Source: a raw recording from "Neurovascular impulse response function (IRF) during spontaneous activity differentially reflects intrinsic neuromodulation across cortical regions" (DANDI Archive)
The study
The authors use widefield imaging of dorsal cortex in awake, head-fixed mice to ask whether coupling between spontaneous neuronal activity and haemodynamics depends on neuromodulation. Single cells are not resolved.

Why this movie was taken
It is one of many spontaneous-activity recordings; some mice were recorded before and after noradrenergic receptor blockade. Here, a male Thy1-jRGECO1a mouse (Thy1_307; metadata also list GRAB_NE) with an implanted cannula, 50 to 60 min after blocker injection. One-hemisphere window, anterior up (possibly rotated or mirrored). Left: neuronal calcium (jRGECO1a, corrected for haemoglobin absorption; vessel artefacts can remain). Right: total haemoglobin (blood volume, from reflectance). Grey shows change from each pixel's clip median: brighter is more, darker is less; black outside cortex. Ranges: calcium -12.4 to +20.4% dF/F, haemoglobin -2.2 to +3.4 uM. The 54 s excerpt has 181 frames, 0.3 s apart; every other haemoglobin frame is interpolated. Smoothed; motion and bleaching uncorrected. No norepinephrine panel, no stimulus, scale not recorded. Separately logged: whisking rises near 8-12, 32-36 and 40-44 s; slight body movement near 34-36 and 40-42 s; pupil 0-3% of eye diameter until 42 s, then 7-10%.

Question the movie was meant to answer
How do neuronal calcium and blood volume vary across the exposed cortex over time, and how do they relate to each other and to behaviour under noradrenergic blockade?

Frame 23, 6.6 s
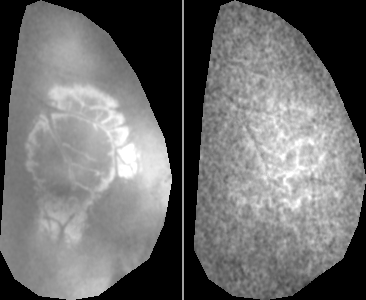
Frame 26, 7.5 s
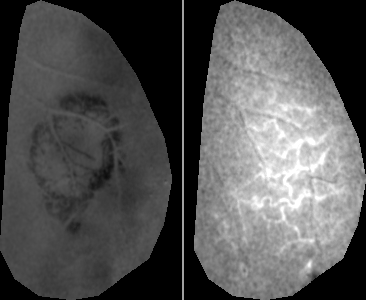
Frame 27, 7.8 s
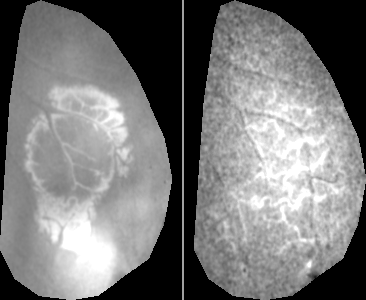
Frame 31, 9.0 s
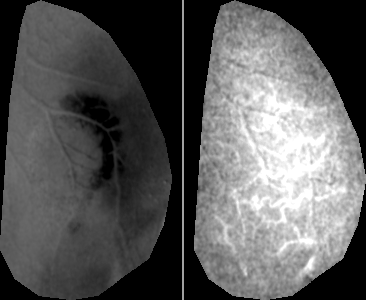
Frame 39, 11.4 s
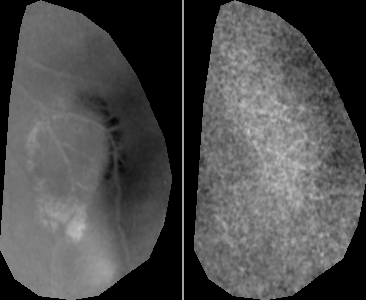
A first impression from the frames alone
Two supply routes, one from the lateral side and one from the midline, fill a shared tortuous vessel mesh at different times. Seen: at 6.6-9.0 s the centrolateral loop and posterior tortuous row fill while the medial-margin branch is not prominent. At 35.4-38.4 s and 44.4-47.7 s the medial-margin branch is brightest and the lateral loop is faint or absent. The zigzag central row fills in both modes. The first mode follows lateral and posterior bursts, and the second follows medial activation with whisking. Established: tortuous vessels where anterior and middle cerebral arterial territories meet are often pial collaterals. Inference: these central vessels may be a watershed that dilates when either territory is active. Local blood there would then depend on which neighbour is active, which could explain why central blood did not match central calcium better than time-shifted controls. The notes treat this as one network.

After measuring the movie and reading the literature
Brain surface vessels widen in two overlapping patterns
In one mouse given noradrenaline-receptor blockers, surface vessels near the midline widened strongly in two bouts and vessels further out in one other, with the twisting vessels between them joining all three, but nearby brain activity explains the middle vessels without needing a second supply route, and the outer pattern was seen only once.

A mesh of twisting surface vessels in this mouse gains blood in bouts. The first reader saw two patterns sharing a zigzag middle: one led by a lateral loop, one by a branch from the midline. That description is confirmed. Over its flanks the medial branch rises 0.15 uM in the first bout and 1.13 and 1.00 in the next two; the loop top does the opposite, 0.87 then 0.07 and 0.14. Randomly placed paths do not reproduce this.

The count narrows it. Of four events here, one has both routes, one the loop alone and two the medial branch alone; the middle joins all four. Over three movies of this mouse the loop acts alone in 1 of 12 events. Along the mesh, likeness to the medial branch fades from 0.90 to -0.25 rather than switching. The lateral bout followed activity raised across the whole window, not only laterally.

The tests that would settle supply - angiography, flow direction, separate activation of each territory - cannot be run. What can be tested is whether the middle vessels need a neighbour to explain them. Calcium beside each central segment predicts it beyond every time shift in 12 of 12 tests, which contradicts the premise that central blood is not linked to central activity. Medial calcium adds in 1 of 12, lateral calcium in 5 of 12. The last counts against a purely local account, though its sign is unchecked and lateral calcium runs opposite to these vessels at 70-80 min. Local calcium also fails for the lateral vessels in 5 of 9 tests. So local drive is supported for the centre and medial branch only.

Vessel-to-vessel fits favour a shared bed, mainly on the medial side; once tissue blood is allowed for, the lateral vessel signal adds nothing clear.

Filling from the midline predicts a lag, and there is none. The mesh tends to lead, but significantly in only 5 of 12 contrast tests and 3 of 12 raw ones, none in this movie, and flank subtraction may exaggerate it. Spread from active tissue back to feeders, known for evoked responses (PMC7481125), is compatible and unproven.

Loops between arterial territories are ordinary mouse anatomy (PMC6026131). What is left as new is a descriptive case in one animal. Medial and lateral vessels act together more at baseline, but arousal and calcium patterns also differ, so blockade cannot be blamed. The 54 s excerpts limit the counts. The source paper was not available; its record does not mention this.

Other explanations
1. A watershed whose shared vessels respond to either neighbour beyond local activity: about 18%. For: medial and lateral vessel signals each add in the main movie (limb R2 0.81 medial, 0.14 lateral, 0.91 both; p 0.002 or less), and the medial signal still adds beyond local tissue blood for limb and medial row in main (p 0.004, 0.032) and at 70-80 min (0.000 both); lateral calcium adds in 5 of 12. Against: beyond local tissue blood the lateral vessel signal adds in 0 of 2 (main: p 0.066, 0.66) and 0 of 2 (70-80 min: 0.946, 0.156); medial calcium adds in 1 of 12; vessels share vessel-type timing, which favours vessel-vessel fits; the lateral mode is one event. Watershed anatomy itself may well exist; the figure is for the function.
2. A wide, state-linked drive of all vessels (arousal, whisking, global activity) with local differences in gain: about 12%. For: whisking accompanies events 2 and 3, lateral vessels are poorly explained by local calcium, and 67% of vessel variance is one component. Against: medial and loop signals separate in events 1-3.
3. Motion, display or excerpting artefact for the pattern itself: under 3%.
4. Window-related or dural vessels: a few percent, not tested. A sharp-edged ring in the calcium panel surrounds this region.
5. Noradrenergic blockade causes the split: cannot tell. Medial-lateral vessel r is 0.82 at baseline, 0.06 and 0.41 after blocker, but four of five baseline events also have a weak loop, pupil medians are 43 versus 4 and 8, and medial-lateral calcium correlation falls alike (0.66 to 0.09 and -0.22). One recording excerpt each.

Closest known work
Nearest opened: PMC7481125 (passages). In awake mice, whisker-evoked haemoglobin and dilation run from arterioles back to upstream pial arteries, about 1.6 mm/s. Same: pial dilation following local activity. Differs: evoked, no shared mesh or two territories.
PMC6026131 (passages): mouse pial anastomoses form loops, most common at the watershed and dense near hindlimb cortex. Same: anatomy inferred here. Differs: post-mortem, no dynamics.
PMC10621965 (passages): in modelled mouse networks collateral flow is low at baseline and changes direction after artery occlusion. Same: segments shared by two territories. Differs: stroke model.
PMC12361817 (passages): neighbouring arterioles in awake mice may oscillate independently. Same: segments in one window differ in time. Differs: vasomotion, no territories.
PMC12604857 (passages): spontaneous blood volume and pial arteriole fluctuations linked to neural activity. Differs: no collaterals.
PMC5851777 (not openable): cited title says arteriole vasomotion is entrained by neural activity; not read.
Left as new: spontaneous, spatially graded recruitment of one tortuous mesh in one mouse. A descriptive case, not a mechanism.

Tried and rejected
A discrete switch between two feeders: graded correlation, and both dilated at 0 s. Filling of the mesh after the medial feeder: no lag found. Central vessels unexplained by local calcium: 12 of 12 tests beat shifted controls; an earlier, larger central box gave R2 0.61-0.76 for limb, row, node and connector. Local drive as a full account of the lateral vessels: passes only 4 of 9. Calcium-map peaks at the posterolateral window edge were not interpreted. Flow reversal cannot be tested from blood volume. The shifted controls number 43 and are not independent, kernels were chosen from six, and no multiple-test correction was made.

